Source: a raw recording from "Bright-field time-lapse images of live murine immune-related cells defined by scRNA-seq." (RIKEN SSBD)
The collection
Single live mouse cells were filmed in bright field, then isolated by an automated cell picker and profiled by single-cell RNA sequencing, which gave each cell its type. One set covers three cell lines (T cell, leukemia, hematopoietic progenitor); the other covers primary peripheral blood mononuclear cells (CD4+ T, CD8+ T and B cells).

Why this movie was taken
It is one of many recordings pairing a cell's live appearance with its sequenced type; it was not chosen for any event and may be uneventful. It shows one primary CD4+ T cell. Genotype, treatment, medium, temperature and substrate are not recorded. Greyscale transmitted light, Nikon Ti2-E, 20x objective, one focal plane; there is no reporter, and brightness is optical contrast that depends on focus. Single panel, 30 frames, 1 min apart, 0 to 29 min. The field is 32 x 32 µm, enlarged 4x (bicubic) to 0.08 µm per pixel from 0.32, so fine detail is limited; contrast is fixed and no frames were dropped or averaged. The crop appears to be re-centred on the cell in each frame (inferred), so travel across the dish cannot be read.

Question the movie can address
What do the cell's outline, size and internal texture look like over 29 min, and do they change?

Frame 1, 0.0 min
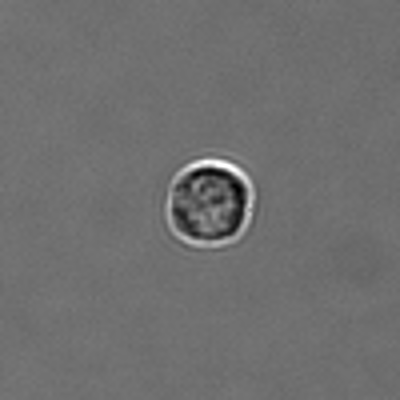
This CD4+ T cell is a circulating helper lymphocyte, and it currently has the compact, rounded form of a resting one. At about 7 µm across including its bright rim, it is close to the size of an unactivated T cell: human resting T cells average about 209 µm³, a sphere just over 7 µm across, and roughly triple in volume when activated (PMC10225623). In such cells the nucleus fills most of the volume, leaving a thin shell of cytoplasm with a few mitochondria. Beneath the membrane, an actin cortex under myosin tension keeps an unattached cell round. When chemokine, adhesion or antigen-receptor signals arrive, actin polymerises on one side and the cell polarises, spreads or crawls.

Here the outline is smooth and nearly circular, slightly flattened along its sides, with no leading edge, uropod or large bleb. The sharp, continuous boundary suggests an intact membrane, though without a viability dye that is an inference. The rim is fainter along one side than the other, which in an evenly round cell is probably optical. The mottled interior probably combines clumped chromatin with overlying organelles, which cannot be separated without a label, and its light and dark patches depend on focus.

The recording tests whether this shape, size and texture hold over 29 min. Polarisation, swelling, shrinkage or blebbing would each point to a different change of state; migration across the dish cannot be judged because the crop apparently follows the cell.

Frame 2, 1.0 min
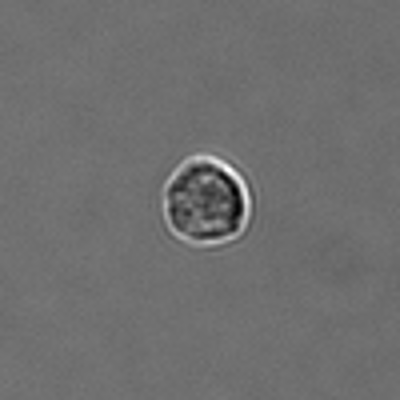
The T cell is reshaping its surface within a minute, so its cortex is probably active rather than static. The near-circular outline has become a blunt, rounded polygon: one flank has straightened, the edge beside it has drawn up into a broad corner, and a weaker corner has appeared on the opposite side. Overall width and height barely change, which argues against marked swelling or shrinkage. The likely cause is local imbalance in the cortex, with actin pushing or the membrane yielding where tension is low while myosin tightens neighbouring stretches. In other lymphocytes, such shallow deformations can precede polarisation, but there is no thin lamellipodium or uropod here, and one frame cannot show commitment to a direction.

The internal mottling has also rearranged. Organelles and nucleus may have shifted, but a loosely attached, slightly irregular cell rolling over, or a small focus change, could alter the texture too, and rolling could explain part of the new outline.

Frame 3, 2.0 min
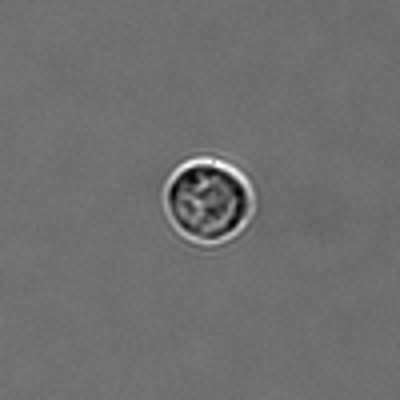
The T cell has rounded up again, so the corners of a minute ago were a reversible deformation and not the start of a stable front and rear. The straightened flank has bowed out and the broad corner has subsided, leaving a smooth, nearly circular outline with only a faint shoulder on one side. The cell is slightly wider and slightly shorter than before, which suggests its contents were redistributed with little change in volume. Cortical tension, generated by myosin pulling on actin, would restore a sphere in this way once a local push or weak spot resolved. Rolling of an irregular cell remains possible.

The interior has changed from fine mottling to coarser bands, with a pale arc along one side that could follow the edge of the nucleus. Nuclear or organelle movement could produce this, but the thicker bright rim suggests that focus or cell height changed too. A tiny interruption in that rim is too small to interpret as a membrane break.

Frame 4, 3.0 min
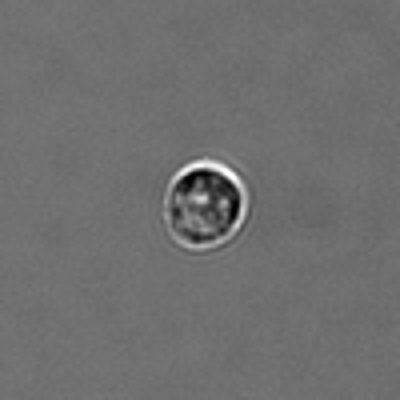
The T cell is still shifting its shape without committing to a front and rear. The slight widening of a minute ago has gone: the cell is now about half a micrometre narrower and marginally longer on the perpendicular axis, a rounded oval with one gently flattened flank. Its projected area changes little, so redistribution of contents or a turn of a slightly oval cell fits better than volume loss. Fluctuating actomyosin tension in the cortex could produce this, but so could rolling, and no protrusion, bleb or uropod favours an active push.

The interior has reorganised again, from bands into compact bright spots, and the pale arc I tentatively linked to the nuclear edge is no longer recognisable, which weakens that reading. The dark inner margin is heavier on one side, but it has been so since the first frame despite the changing texture, so it may be optical and does not show that the nucleus lies off-centre. Whole-cell rotation would change texture and outline together; a focus or tilt change could also contribute, since the bright rim is uneven.

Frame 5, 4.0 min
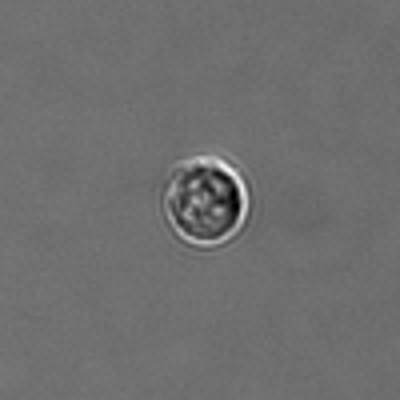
The T cell has changed one sector of its edge while the rest of its outline has become rounder, the first local loosening of the boundary in this recording. There the smooth bright rim has become uneven and partly interrupted, and a pale crescent up to about 1 µm wide separates the outer edge from the darker cell body. A thin layer of organelle-poor cytoplasm may be pushing out, either as a small actin-driven ruffle or as a shallow bleb where membrane has lifted off a weakened cortex. Neither is confirmed: the crescent borders the side where the rim has been faintest from the start, so a local tilt or fold passing out of focus could look similar.

Overall size is nearly unchanged and the rest of the boundary stays sharp, so lysis or general swelling is unlikely. The interior has again rearranged into scattered spots. The darker margin opposite persists, but since it has kept to that side throughout it cannot show whether the cell has turned. If the crescent grows or persists, it would support polarisation; quick retraction would favour a transient bleb or ruffle.

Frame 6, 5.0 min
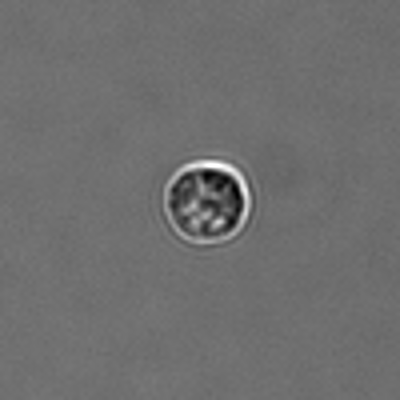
The T cell has lost the pale crescent within a minute, and its dark body again reaches a smooth, continuous rim all the way round. A feature that disappears this quickly does not support a lasting leading edge. It fits a small ruffle collapsing as its actin disassembles, or a shallow bleb retracting as a new actin cortex forms beneath the membrane and myosin pulls it in; in other cells, blebs commonly retract within a minute or two. A surface fold that turned out of view or focus would look the same.

The cell is also a few tenths of a micrometre shorter along one axis and slightly wider along the other, so it has rounded up with little change in projected area. The restored boundary also argues against a lasting membrane rupture there. Inside, bright patches now cluster toward one side while the opposite margin is darker. Organelle movement, rolling or tilt could each cause this, and rolling could account for both the texture and the lost crescent.

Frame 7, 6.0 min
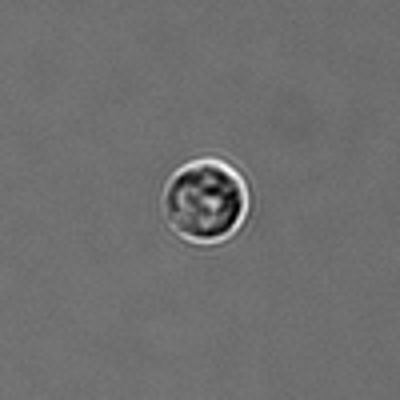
The T cell's edge has again changed in one restricted sector, while most of its body stays round and its overall width and height hold almost constant. In that sector the bright rim fades and the dark inner margin breaks off, so grey, low-contrast material reaches the edge without an obvious bulge. A thin, organelle-poor layer of cytoplasm could be flattening or beginning to push out there, as in a small ruffle or shallow bleb. But the rim on this side has been the faintest since the first frame, so a small tilt or focus change could make it disappear without any cortical event. On roughly the opposite side, the edge has straightened slightly, perhaps under higher local actomyosin tension.

The unchanged size argues against swelling, and nothing visible is escaping, so a membrane break is unlikely. Inside, the cluster of bright patches has given way to a curved pale band and a central bright spot beside a dark one. Nuclear or organelle movement could do this, as could rolling, which remains a single explanation for both rim and texture. Repeated local changes suggest a restless surface, not yet a polarised cell.

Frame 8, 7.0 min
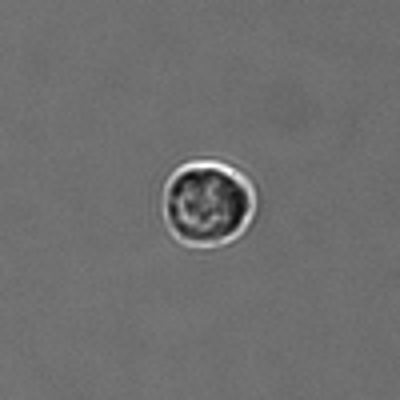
The T cell has pushed one side out into a blunt, broad corner, while the sector where the rim had faded a minute ago has regained a continuous edge. It is about half a micrometre longer along the axis through the corner and little changed across it. The flank that had begun to straighten is now flatter and leads into the corner, so these two changes may be linked: myosin tightening the cortex there could drive cytoplasm into a softer neighbouring stretch, or actin could be pushing the corner outward. A slightly flattened cell rolling over would also fit.

The outline spreads over slightly more area, but a modest flattening could explain that without swelling. The dark margin follows the surface into the corner, so the cell body itself bulges there, unlike a thin lamellipodium or clear bleb. Inside, the central bright and dark spots have given way to finer mottling, while a pale curved band remains. The shape recalls the reversible corner at 1 min, so lasting polarisation is unproven.

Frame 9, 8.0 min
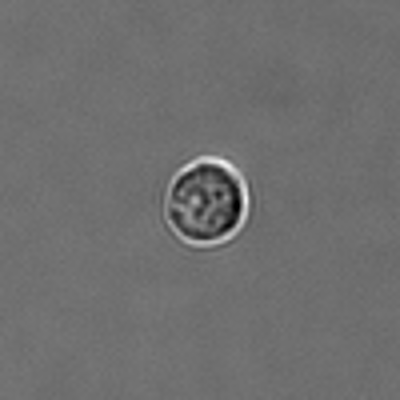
The T cell has withdrawn the blunt corner within a minute, so that bulge was not the start of a stable front. The cell is about 0.7 µm narrower along the corner's axis and about 0.3 µm longer across it. A new, weaker corner has risen about a quarter-turn away, again beside a flattened flank. Myosin could be pulling in the old bulge while pressure deforms another soft stretch of cortex. A quarter-turn of an unchanged cell could also explain much of this: it carries the same corner-and-flank pairing to the new position and exchanges the long and short axes, leaving only about 0.3 µm of narrowing on each to explain.

Projected area falls by a little under a tenth, reversing the last increase, so changing cell height or tilt is likelier than real volume loss. The rim is faint along the side where it has always been weakest, and a pale streak reaches it, without a clear bleb. Inside, a round bright spot beside dark spots has replaced the curved band; organelle movement, tumbling or focus could explain this.

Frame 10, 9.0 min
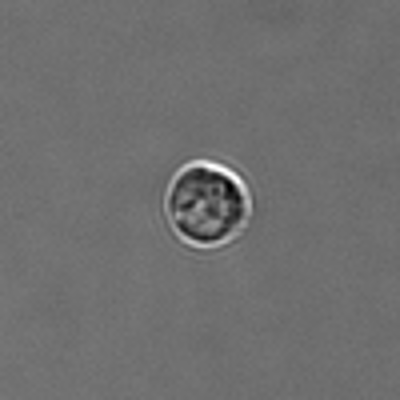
The T cell has loosened one sector of its surface again, this time beside a newly flattened flank. Next to that flank, the smooth rim widens into uneven grey material under 1 µm thick that lies outside the dark cell body, much like the crescent at 4 min. It lies away from the side where the rim has always been faint, so a real surface change is better supported here. A small ruffle or shallow bleb could look like this, with myosin tightening the flattened stretch and pressing cytoplasm toward a weaker neighbouring cortex, though a tilted or out-of-focus fold is not excluded.

The flank that was flat a minute ago has bowed out, and the cell is slightly wider and shorter, with little net change in area, so swelling is unlikely. The rim the pale streak had reached is continuous again, which argues against a lasting break there.

The darkest margin now lies beneath the flattened flank. The internal spots change too much between minutes to be followed individually, so the texture cannot show whether the cell has turned.

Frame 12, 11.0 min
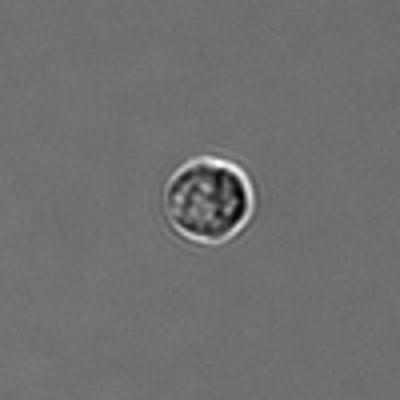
The T cell has smoothed the sector that was uneven at 9 min, and its edge then faded and recovered on roughly the opposite side, so its cortex still shows no lasting front. At 10 min the rim there became a pale, broken layer with a bright spot just inside it. By 11 min that layer has mostly gone, leaving only a faint stretch of rim. Brief ruffles or shallow blebs, removed as actin turns over or the cortex re-forms, would fit. The second disturbance is less certain than the first: it falls on the side where the rim has been faintest from the start, and edge contrast dropped around much of the cell in the same minute, so focus or tilt may account for it.

The body is now bluntly polygonal, with two low corners between straightened flanks, perhaps from uneven myosin tension. Width and height stay close to 7 µm, arguing against swelling or shrinkage. The internal mottling has rearranged, but organelle movement cannot be separated from rolling or focus.

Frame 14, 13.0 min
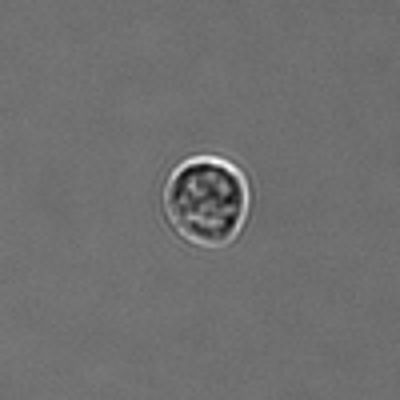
The T cell rounded up and then stretched into a blunt egg shape, its clearest elongation of recent minutes but still short of established polarity. By 12 min both low corners had relaxed into a nearly circular outline, while the rim on one side faded into grey, low-contrast material. By 13 min that rim is continuous again, though weak, and the cell has lengthened to about 7.5 µm, narrowed to under 7 µm, and tapered between two flattened flanks.

Myosin tightening those flanks could squeeze cytoplasm into a softer end. The taper lies close to one of the corners seen at 11 min, so the same stretch of cortex may have yielded twice, but a slightly elongated cell tumbling would also alternate between round and oval views. Dark cell body extends into the taper behind a pale internal band, unlike an organelle-free lamellipodium or bleb. Projected area changes little, which argues against swelling. The band could mark organelles or a nuclear edge, but rolling or focus could also produce it.

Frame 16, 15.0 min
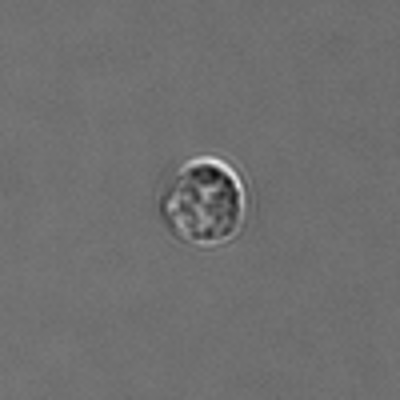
The T cell has concentrated its surface activity in one sector and now pushes out a small, blunt point there, the most distinct protrusion so far. By 14 min the egg-shaped taper had relaxed into a near circle, so that elongation was also temporary. Meanwhile the sector whose rim was already weak at 13 min opened into a grey layer outside the dark body. By 15 min the layer has become an angular projection with a bright spot inside and a dark outer edge, beside a flattened flank that has lost its bright rim.

Loosening followed by protrusion in the same sector fits a locally weakened cortex yielding to pressure, or actin pushing out a ruffle. The altered outline makes this more than a faded rim, but contrast fell over the whole cell at 15 min, so a focus or height change contributed and the reversed edge contrast need not mean a thin protrusion. This is also the side whose rim has been faintest throughout, with the darker margin opposite, so that asymmetry is not evidence of polarity. Overall size barely changes, arguing against swelling. Persistence beyond a minute or two would favour polarisation over another passing ruffle or bleb.

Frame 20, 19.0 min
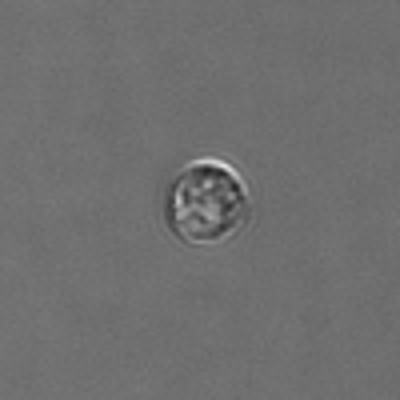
The T cell withdrew the blunt point within a minute, rounded up, and then pushed out a larger lobe on the same side, still without keeping a front. At 16 and 17 min it was nearly circular and compact, about 6.5 µm across. At 18 min that side bulged into an uneven lobe bordered by a small notch, lengthening the cell to about 7.7 µm along that axis, while part of the opposite edge flattened. By 19 min the lobe had smoothed into a thin grey layer outside a pale streak. Repeated activity there could reflect a patch of cortex that yields, is rebuilt with actin and pulled in by myosin, then yields again. The point and the lobe change the outline, so they are not only faded rim, but this is also where the rim has been faintest since the first frame, so surface changes may simply be easiest to notice there.

From 15 min the cell is lower in contrast, and parts of its edge have turned from bright to dark, which indicates a shift in focus or cell height. The concentric rings at 17 min might include a nuclear outline, but they vanish by 18 min, so tumbling or focus is as likely. With the edge altered in this way, the small span at 16-17 min is not good evidence of shrinkage, and there is no sustained swelling.

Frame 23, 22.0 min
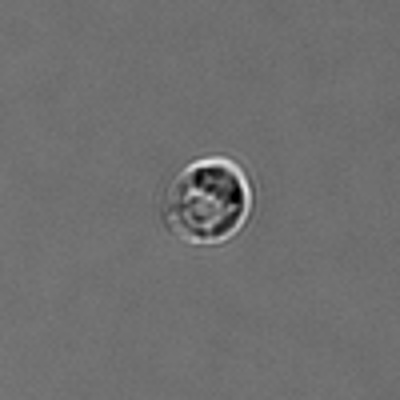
The T cell has loosened its edge again near the side that bulged before, while its body lengthened and then rounded up. At 20 min that side had a continuous dark edge and the cell was a narrow oval. By 21 min it had stretched to almost 8 µm, with a blunt corner on the opposite flank and a ragged rim on the side that had bulged. By 22 min the body had shortened to about 7 µm along that axis, but a pale layer roughly 1 µm wide lies outside the dark body, taking the span through the layer to about 7.6 µm.

A weak cortical patch yielding as a bleb, or actin rebuilding a ruffle, would explain the layer. It is centred somewhat further round than the point at 15 min and the lobe at 18 min, so it need not be the same patch of membrane. A spatial bias remains possible, but the rim along this side has been faint in every frame, which makes disturbances there easier to see. Tilt remains possible, and there is still no lasting front. The brief stretch argues against sustained swelling.

The dark material now crowds the far side more than before, and a ring about 3 µm across appears within the cell. This could be displaced organelles or part of the nuclear outline, but the stronger contrast and thicker rim suggest changed focus or cell height.

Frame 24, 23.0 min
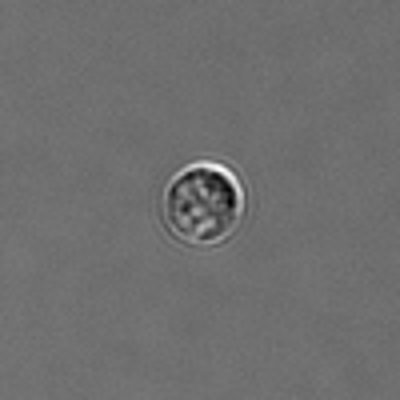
The T cell has cleared the pale layer within a minute and rounded up into its smoothest, most nearly circular outline of recent minutes. The dark body again meets a thin, continuous rim there. This fits a bleb being drawn in once actin and myosin rebuild the cortex beneath its membrane, or a ruffle collapsing as its actin disassembles, although a fold tilting out of view would also vanish. Yet another local disturbance has therefore passed without becoming a lasting front.

The cell is now about 6.6 µm across, slightly smaller than before. Losing the layer and becoming more spherical could account for this, so true volume loss need not be involved, and the intact-looking boundary gives no sign of rupture.

Inside, the 3 µm ring has broken up into scattered bright and dark spots, which weakens its reading as a nuclear outline. A nucleus would not disappear, so tumbling or a change in focus is likelier, perhaps with some organelle movement.

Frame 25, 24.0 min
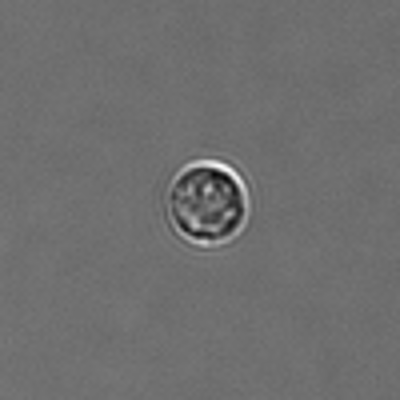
The T cell has stayed rounded for a second minute, with no new ruffle, bleb or corner, so its cortex is in a brief quiet spell. The recurrent side keeps a smooth, continuous rim, as expected if rebuilt actin and myosin tension are holding the membrane there. The cell is perhaps a few tenths of a micrometre longer along one axis and little changed across it, too small a difference to show swelling.

The interior has changed more than the surface. Dark material now lines the recurrent side as well as the far side, just outside an angular pale band that partly encloses a greyer centre. The band could follow the nuclear edge, with cytoplasm and organelles in the dark layer, but earlier bands and rings vanished within a minute. Tumbling or a focus change under a stable outline is at least as likely, so the darker margin cannot be read as cortical thickening.

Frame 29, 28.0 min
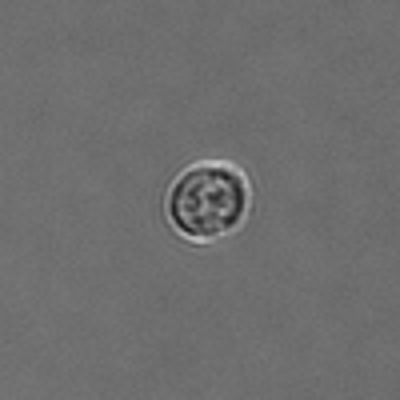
The T cell's quiet spell ended with a smooth, pale cap pushing out, the most bleb-like protrusion in the recording. At 25 min the cell was still round, with only a shallow corner and a broader rim on another flank. By 26 min the cap stood about 1 µm beyond the dark body and lengthened the cell by about 0.6 µm, and by 27 min it was gone and a dark, clean edge was back. Its domed, nearly textureless form suggests membrane and fluid cytoplasm lifting off a weakened cortex, then being pulled back as actin and myosin rebuild it. A ruffle or tilted fold remains possible. In T cells depleted of Arp3, blebs expand over about 19 s and retract over about 32 s (PMC7028084), so a bleb could come and go unseen between frames here.

The cap lies on a flank next to the one that carried the layer at 22 min, and about a quarter-turn from the point at 15 min and the lobe at 18 min. It therefore shows local yielding but not one fixed weak spot, unless the cell has turned. By 28 min the cell is a slightly skewed oval, with one flank flattened and faintly notched close to where the cap stood, perhaps from uneven cortical tension. Its span is still about 7 µm, so there is no swelling. The dark margin now runs almost all the way round and the bright rim is duller, which points to changed focus or cell height more than to moved organelles.

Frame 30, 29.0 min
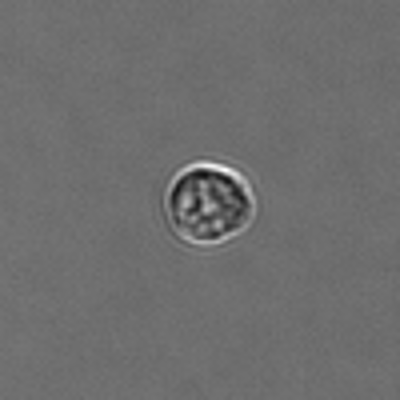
The T cell ends the recording still deforming its surface without having polarised. It has pushed a blunt corner out between two straightened flanks, one of them the flank that was already flattened and notched a minute ago. The notch has smoothed into a continuous rim, so it was not a lasting membrane break. Myosin tightening these flanks could squeeze cytoplasm into the softer stretch between them, though a tumbling, slightly irregular cell would look similar. The cell is only about 0.3 µm longer along the corner's axis and still about 7 µm across.

The dark margin no longer runs almost all the way round, and bright spots now fill the side where it faded. The sharper rim suggests that focus or cell height contributed, so organelle movement is unproven.

Across 29 min, the cell showed no swelling and no clear shrinkage, while outline and texture kept changing. Corners, layers, the lobe and the cap arose on several flanks, so no fixed weak region is established. This fits a small, probably living T cell with an active cortex, but its activation state cannot be read from shape alone.

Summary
A CD4+ T cell in this compact form is probably held round by a tense actomyosin cortex around a nucleus-filled interior. Here the cell stayed about 7 µm across but kept deforming without polarising. Blunt corners rose and subsided early (1, 7-8 min), and thin, pale layers appeared at the edge at 4 and 9 min and were soon gone. The cell became egg-shaped at 13 min, pushed out a blunt point at 15 min and withdrew it by 16 min.

A larger lobe bulged from the same side at 18 min, and a pale layer followed a little further round at 22 min. After a smooth spell at 23-24 min, a bleb-like cap stood out on a neighbouring flank at 26 min and was gone by 27 min. A blunt corner bulged at 29 min. Local cortical weakening under pressure, followed by actin rebuilding and myosin pull, would explain these cycles. Actin-driven ruffling, or an irregular cell tumbling, could look similar. No lasting front, uropod, sustained swelling or lysis appeared; the cell was rarely more than a fifth longer than wide, whereas a polarised CD8+ T cell from the same collection was typically about 1.7 times as long as wide.

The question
The movie answers this partly. For outline the answer is fairly clear: the cell stays small and mostly round (0, 5, 29 min), with repeated shallow corners, edge layers and brief protrusions (9, 18, 26 min). Its span is usually near 7 µm, with brief extremes of almost 8 µm at 21 min and about 6.5 µm at 16-17 and 23 min. Its projected area averages roughly a tenth smaller after the first 10 min, but this goes with lower edge contrast, strongest at 15-21 min, so shrinkage is not established; projected size is also not volume.

Internal texture changes from mottling (0 min) to clustered bright patches (5 min), a ring (22 min) and scattered spots (29 min). It turns over so fully that frames 1 min apart are no more alike than frames 10-15 min apart, whereas a B cell from the same collection kept a recognisable pattern from minute to minute. The cause is unresolved, because organelle movement, tumbling and focus cannot be separated in one unlabelled plane.

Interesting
1. The cell's surface loosens and recovers within about one to two minutes (4-5, 22-23, 26-27 min). This could be bleb turnover: in other cells, blebs expand in 10-30 s and retract over 1-2 min (PMC4632591), and in Arp3-depleted T cells they are faster still (PMC7028084), so some would be missed at 1 min sampling. My confidence is moderate that the edge changes, low on mechanism. Imaging actin and membrane labels every few seconds would distinguish a bleb, which starts without actin, from a ruffle. Myosin inhibition should suppress blebs.

2. Bulges or layers recurred on one general side at 15, 18 and 22 min, which might mark a weak cortical region. Confidence is very low. That side had the faintest rim in every frame from 0 min, as did a similar side of another CD4+ T cell in the collection, so optics may make changes there easier to see. The layer at 9 min, the cap at 26 min and the corner at 29 min lie on other flanks, and rotation is untracked. Volumetric imaging with ezrin and nuclear labels could test whether one region recurs and whether it is poor in membrane-cortex linkers.

3. The interior loses its pattern within a minute, including a ring about 3 µm across at 22 min that broke up by 23 min. Confidence is fairly high that the image changes this fast, low on why: the cell may be tumbling, shifting in focus or moving its organelles. Nuclear and mitochondrial dyes with fast z-stacks would separate these.

